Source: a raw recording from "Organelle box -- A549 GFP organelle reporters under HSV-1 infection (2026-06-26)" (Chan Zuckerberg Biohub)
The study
Live A549 human lung adenocarcinoma cells, each well carrying one GFP-tagged organelle marker (six in the set), were left uninfected or infected with mCherry-tagged herpes simplex virus 1 (HSV-1) at MOI 3 and imaged every 3 h on a spinning-disk confocal.

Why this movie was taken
It is one of 32 infected fields (wells B6, C6) for the CLTA marker, with 9 uninfected fields (well A6) for comparison; the collection records organelles during infection. Nobody chose this field for what it shows. Top left: GFP-CLTA, a marker for clathrin-coated vesicles (maximum projection, perhaps not spanning the cells' whole depth). Top right: label-free phase, one plane. Bottom left: viral mCherry, which fills infected cells, one plane. Bottom right: Hoechst (DNA), one plane. Seven frames at 0, 3, 6, 9, 12, 15 and 18 h after virus was added; 0.352 µm per pixel. Contrast is fixed, gamma 0.7; bright parts can saturate. There is no correction for bleaching, drift or focus. Cells can move, divide or detach unseen between frames.

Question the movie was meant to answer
Over 18 h after HSV-1 is added, do the clathrin marker, cell shape, viral mCherry and nuclear DNA stain change, and if so, when and in which cells?

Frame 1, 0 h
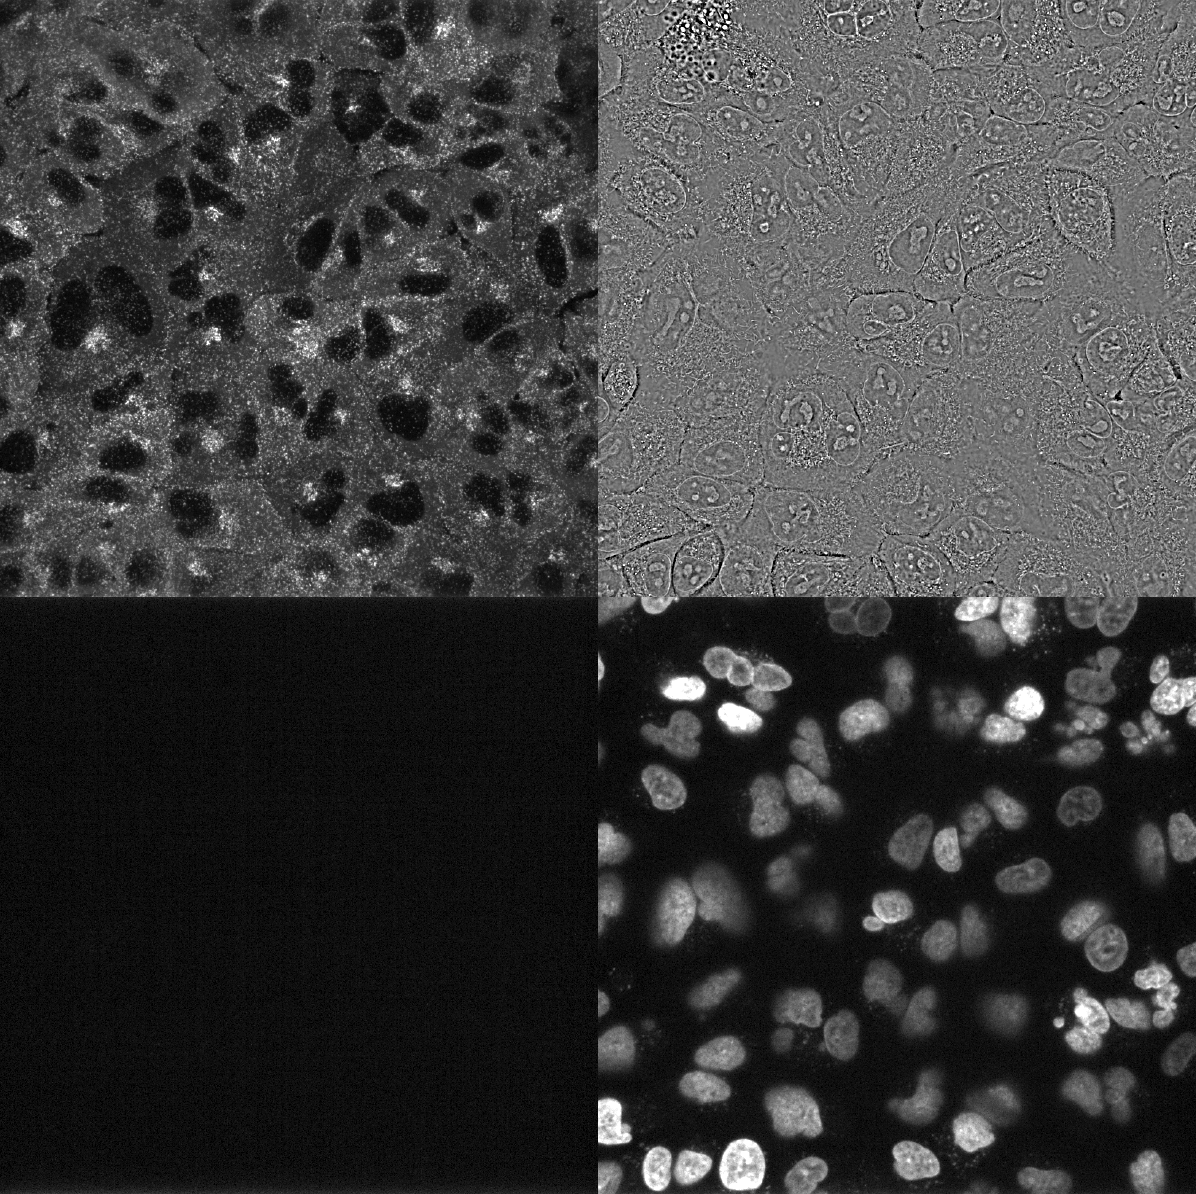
These A549 cells form a nearly confluent epithelial sheet, still running normal membrane traffic before infection could have reshaped it. Clathrin light chain A (CLTA) is part of the lattice that coats vesicles budding from the plasma membrane during endocytosis and from the trans-Golgi network and endosomes during sorting. GFP-CLTA shows both pools: fine puncta scattered through each cell, and brighter clusters beside many nuclei, probably Golgi and recycling endosomes. The haze between them is probably unassembled clathrin, and the nuclei exclude it.

HSV-1 is known to deliver its DNA into the nucleus, express genes in a cascade, build replication compartments there, and later use Golgi and endosomal membranes for envelopment and exit. The experiment asks whether that programme disturbs the clathrin pools, cell shape and chromatin.

No cell shows mCherry above background, as expected before viral genes are expressed; this does not tell us which cells virus has entered. Phase shows flat, spread cells with distinct nucleoli. Nuclei already vary: many are oval, but some are lobed or split into clusters of small bodies, and a few stain very brightly. One coarsely granular, probably dying cell lies near the upper edge. These abnormalities precede any plausible viral effect and should not later be credited to HSV-1.

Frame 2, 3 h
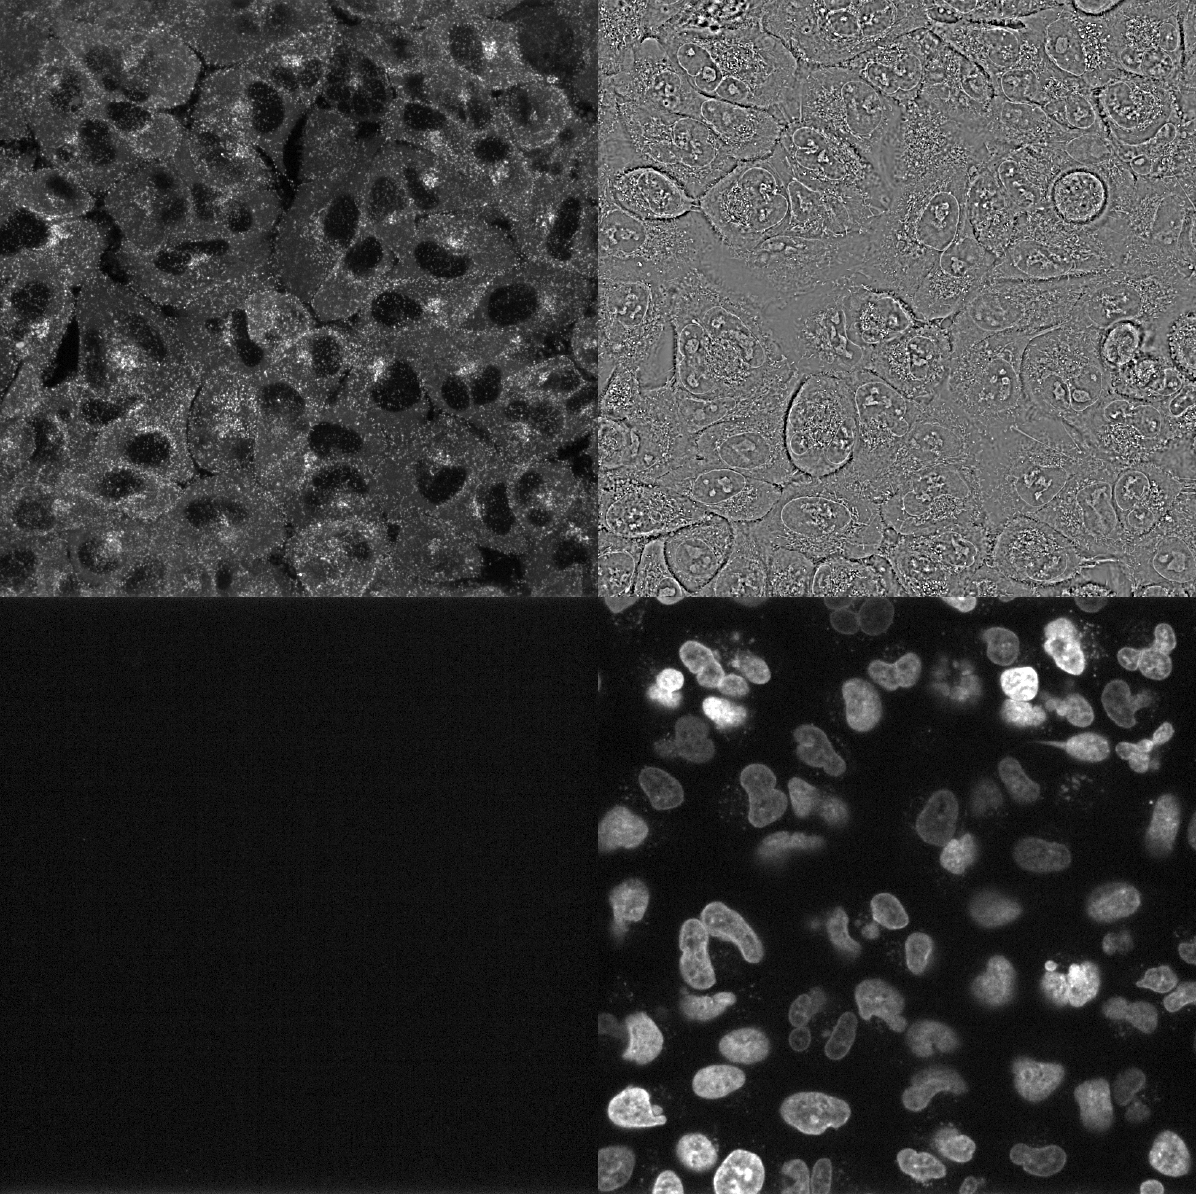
The sheet loosens slightly while the infection stays silent in the reporter. No cell shows viral mCherry above background. In other cells, HSV-1 genomes can reach the nucleus and start immediate-early transcription by 3 h, so infection may have begun without enough mature fluorescent protein to detect.

Clathrin traffic looks largely intact: GFP-CLTA still marks scattered puncta and juxtanuclear clusters, with no general dispersal or loss. Narrow GFP-free slits have opened between some neighbours, and several cells have sharper, more raised borders in phase. These cells have probably retracted or crawled apart; early virus effects and ordinary motility or handling could all contribute.

One cell at upper right is now nearly spherical, and only faint DNA specks lie beneath it in the Hoechst plane. It could be rounding for mitosis or detaching and dying, with its chromatin out of plane. Nuclei have moved and many show a crisper rim, but a focus shift could explain that, so I would not yet call it viral chromatin remodelling.

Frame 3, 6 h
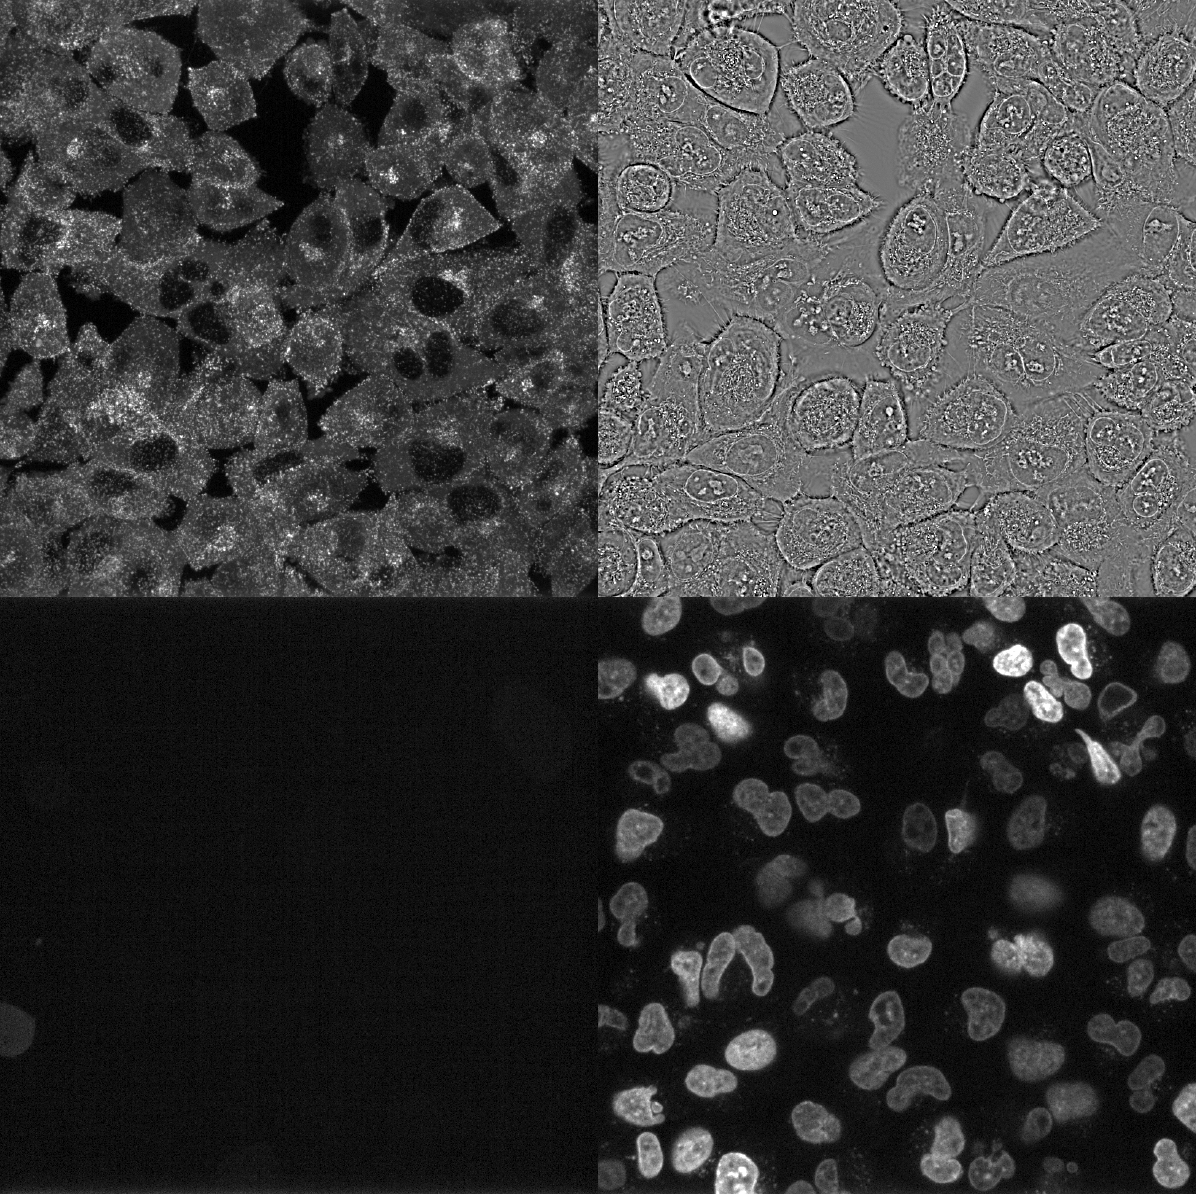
Infection now crosses the reporter's detection threshold, and the epithelial sheet begins to pull apart. One cell at the left edge contains weak viral mCherry, and two or three others are barely above background, so viral expression is starting unevenly. Retraction is far more widespread: many cells are compact, angular or rounded, and gaps open throughout the sheet, though they still take up only about 6% of the field. Uninfected fields imaged on the same schedule do the opposite, staying flat and closing gaps by 6 h, so handling alone is unlikely to explain it. Early viral cytoskeletal effects are the likelier cause, even in cells still below mCherry detection, although the uninfected cells started less crowded.

Two of the faintest mCherry-positive cells, including a newly rounded one, overlie nuclei with hollow centres and thin Hoechst rims. That fits chromatin pushed outward by growing replication compartments, as known for HSV-1 (PMC6832731), so some rim changes are no longer well explained by focus alone. Most nuclei keep textured interiors.

GFP-CLTA puncta and juxtanuclear clusters persist, so the clathrin pools are not collapsing. Nuclear shadows have faded in many cells, probably because contracted, thicker cells place clathrin-bearing cytoplasm above the nucleus in projection.

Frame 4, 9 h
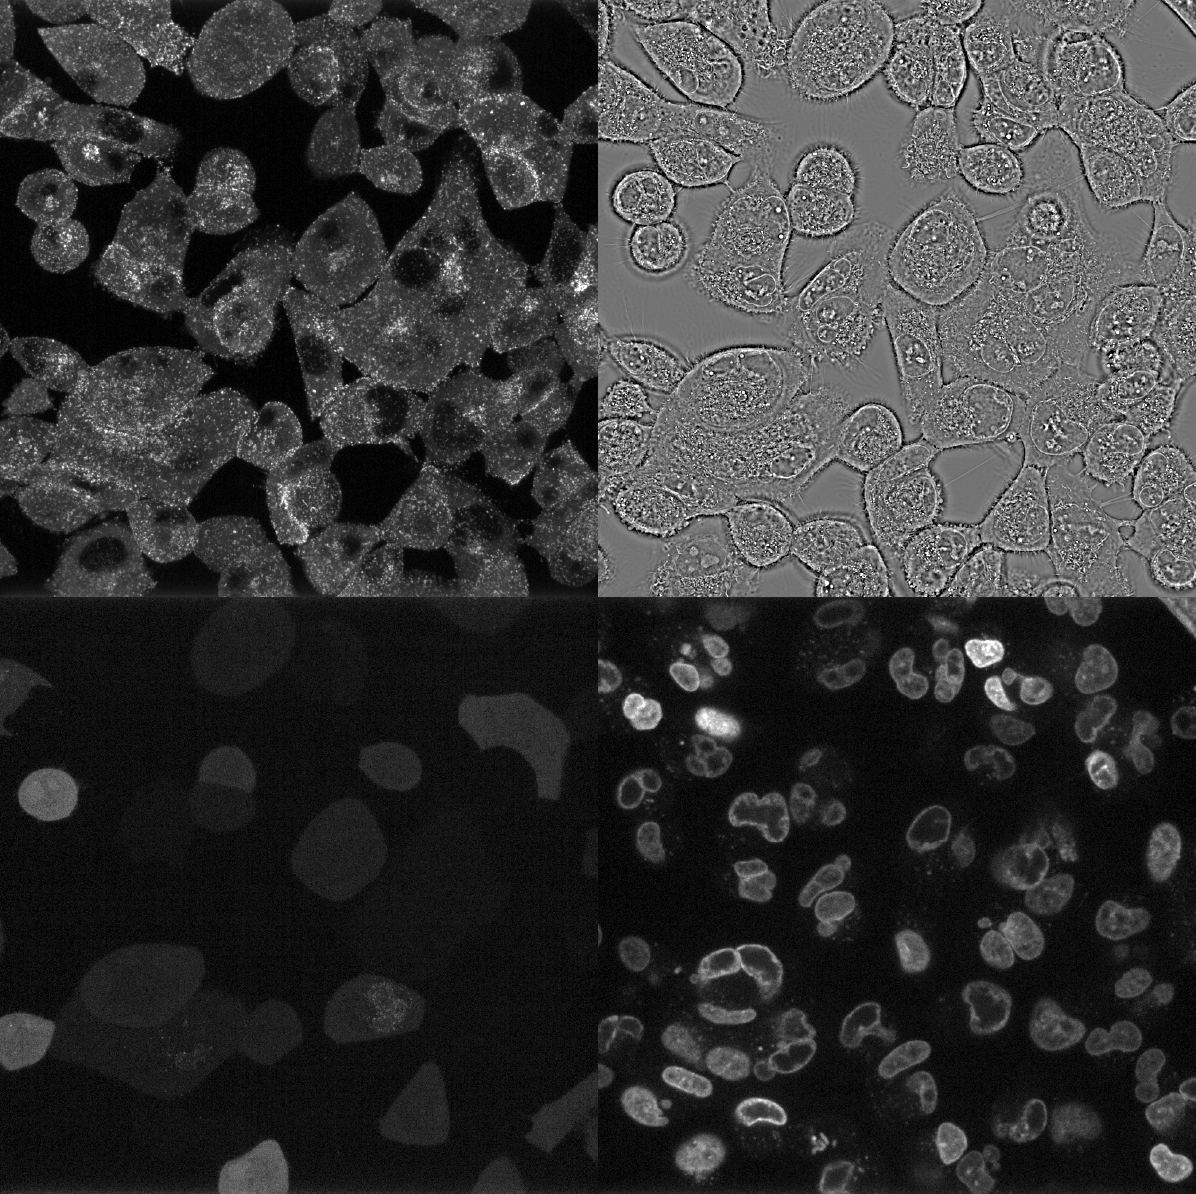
Infection has moved into its replication phase in many cells. About 25 now contain viral mCherry, from barely detectable to strong, and together they make up roughly a third of the cell-covered area, so cells remain out of step. Nearly half of the measurable nuclei in mCherry-positive cells show Hoechst pushed into a thin, uneven rim around a hollow interior, against about one in seventeen in cells without detectable mCherry and almost none in uninfected fields. This pairing strengthens the case for replication compartments displacing host chromatin. In two infected cells, mCherry puncta also cluster over hollow nuclei, perhaps viral protein or particles assembling there, although the tag's identity is not given.

The sheet makes its largest contraction, breaking into islands, with cell-free space rising from about 6% to 23% of the field. Many infected cells are smooth-edged or rounded, but one member of a rounded pair is strongly mCherry-positive and its neighbour is not, so rounding does not track the reporter. Two large multinucleate-looking areas could be fused cells, or simply overlapping or large A549 cells.

GFP-CLTA puncta persist. Some infected cells lack an obvious juxtanuclear cluster while others keep one, so clathrin reorganisation is not yet a consistent response.

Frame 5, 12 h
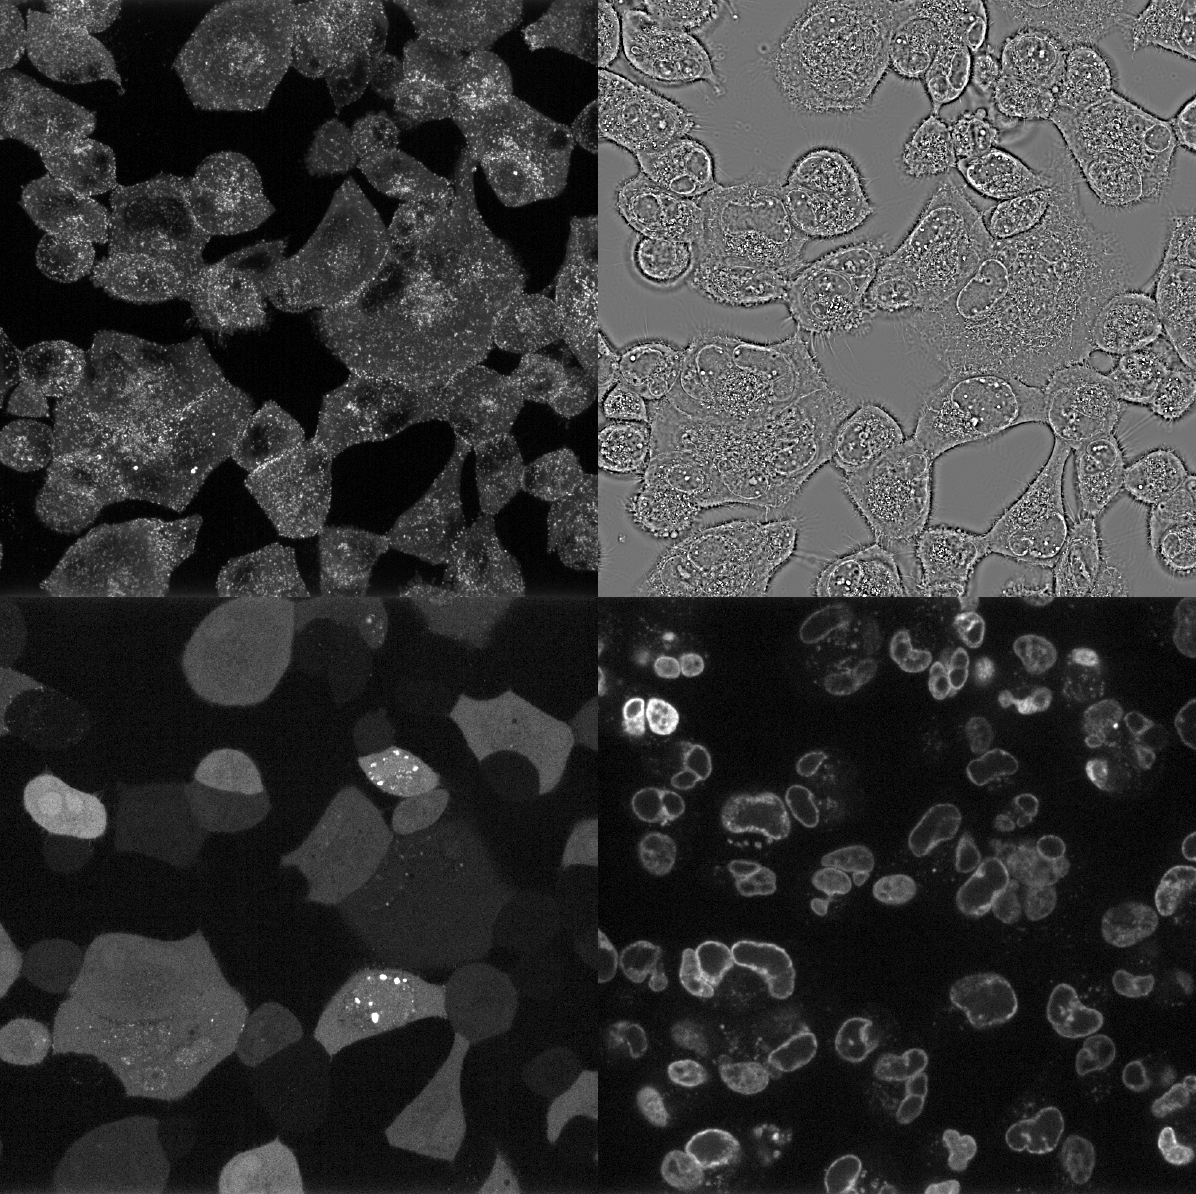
Viral expression has spread from a minority to most cells, filling about three quarters of the cell-covered area, and earlier positives have brightened, so late infection is now widespread but still out of step. Hollow nuclei with thin Hoechst rims now make up half of those measurable in mCherry-positive cells, as expected if replication compartments keep expanding. In one cell, the fine mCherry puncta seen over its hollow nucleus have given way to a few large, bright bodies in and around it; a second cell has similar bodies. Viral protein is probably accumulating in assembly sites or aggregates.

Fusion is not shown in the lower-left pair, although its two cells now have nearly equal mCherry. A line of GFP-CLTA puncta and a thin mCherry-poor seam still follow their border, so the dimmer cell has probably just caught up. In the central area several nuclei have gathered together in one uniform cytoplasm, so fusion is possible there; its border with the mCherry-brighter neighbour is sharp and also carries clathrin puncta.

GFP-CLTA puncta persist at the same density, and juxtanuclear clusters are about as frequent per cell area as before, including one near the central nuclei. The clathrin pools differ between cells but show no field-wide dispersal.

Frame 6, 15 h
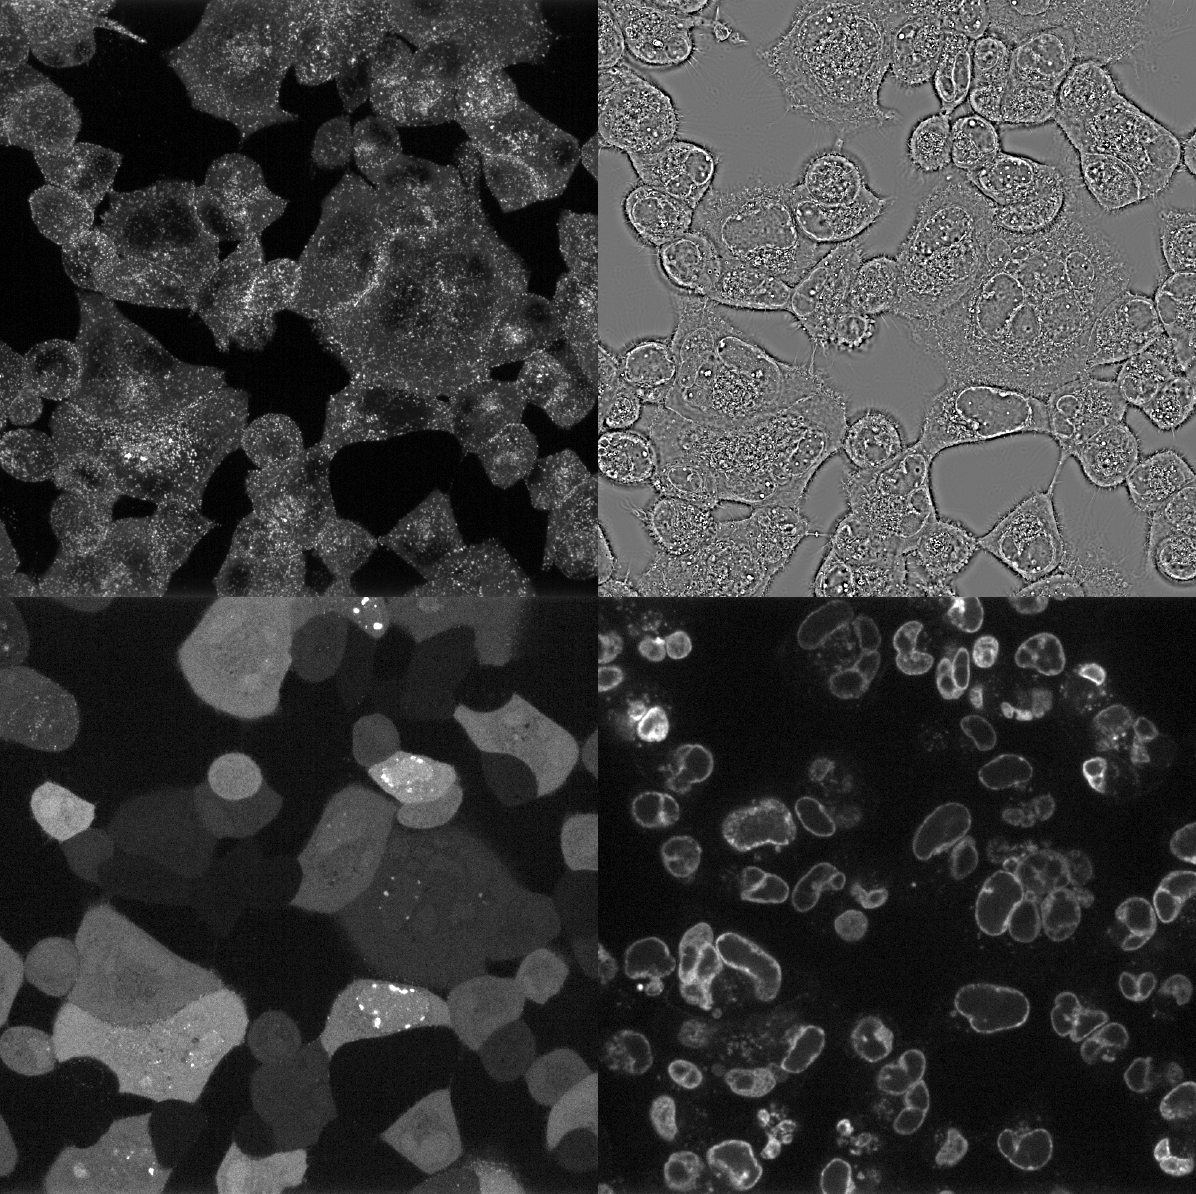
Late infection deepens without synchronising the cells: nearly all now contain detectable viral mCherry, at very different levels, and more than half of the measurable nuclei in positive cells are hollow with thin Hoechst rims, consistent with continued replication-compartment growth. The lower-left cells have diverged. The lower one, dimmer at 9 h, is now clearly the brighter, with a sharp mCherry step along the same clathrin-lined border; shared cytoplasm would not sort itself out this way, so they remain separate. The central multinucleate area is brighter but uniform and still dimmer than its neighbour, so fusion is still possible among its own nuclei.

In the lower central cell, large mCherry bodies now mostly line the edge of the hollow nucleus, and a third cell, at the upper edge, has gone from small puncta to similar bodies. Viral protein is probably coalescing and being pushed to the nuclear margin.

GFP-CLTA puncta persist. In the central area the cluster beside the nuclei has loosened into scattered puncta, a local dispersal of the probable Golgi and endosomal pool. Puncta still align along the border with the brighter neighbour, perhaps clathrin concentrated at that contact or overlapping membranes; others stay coarse and clustered in the lower-left pair.

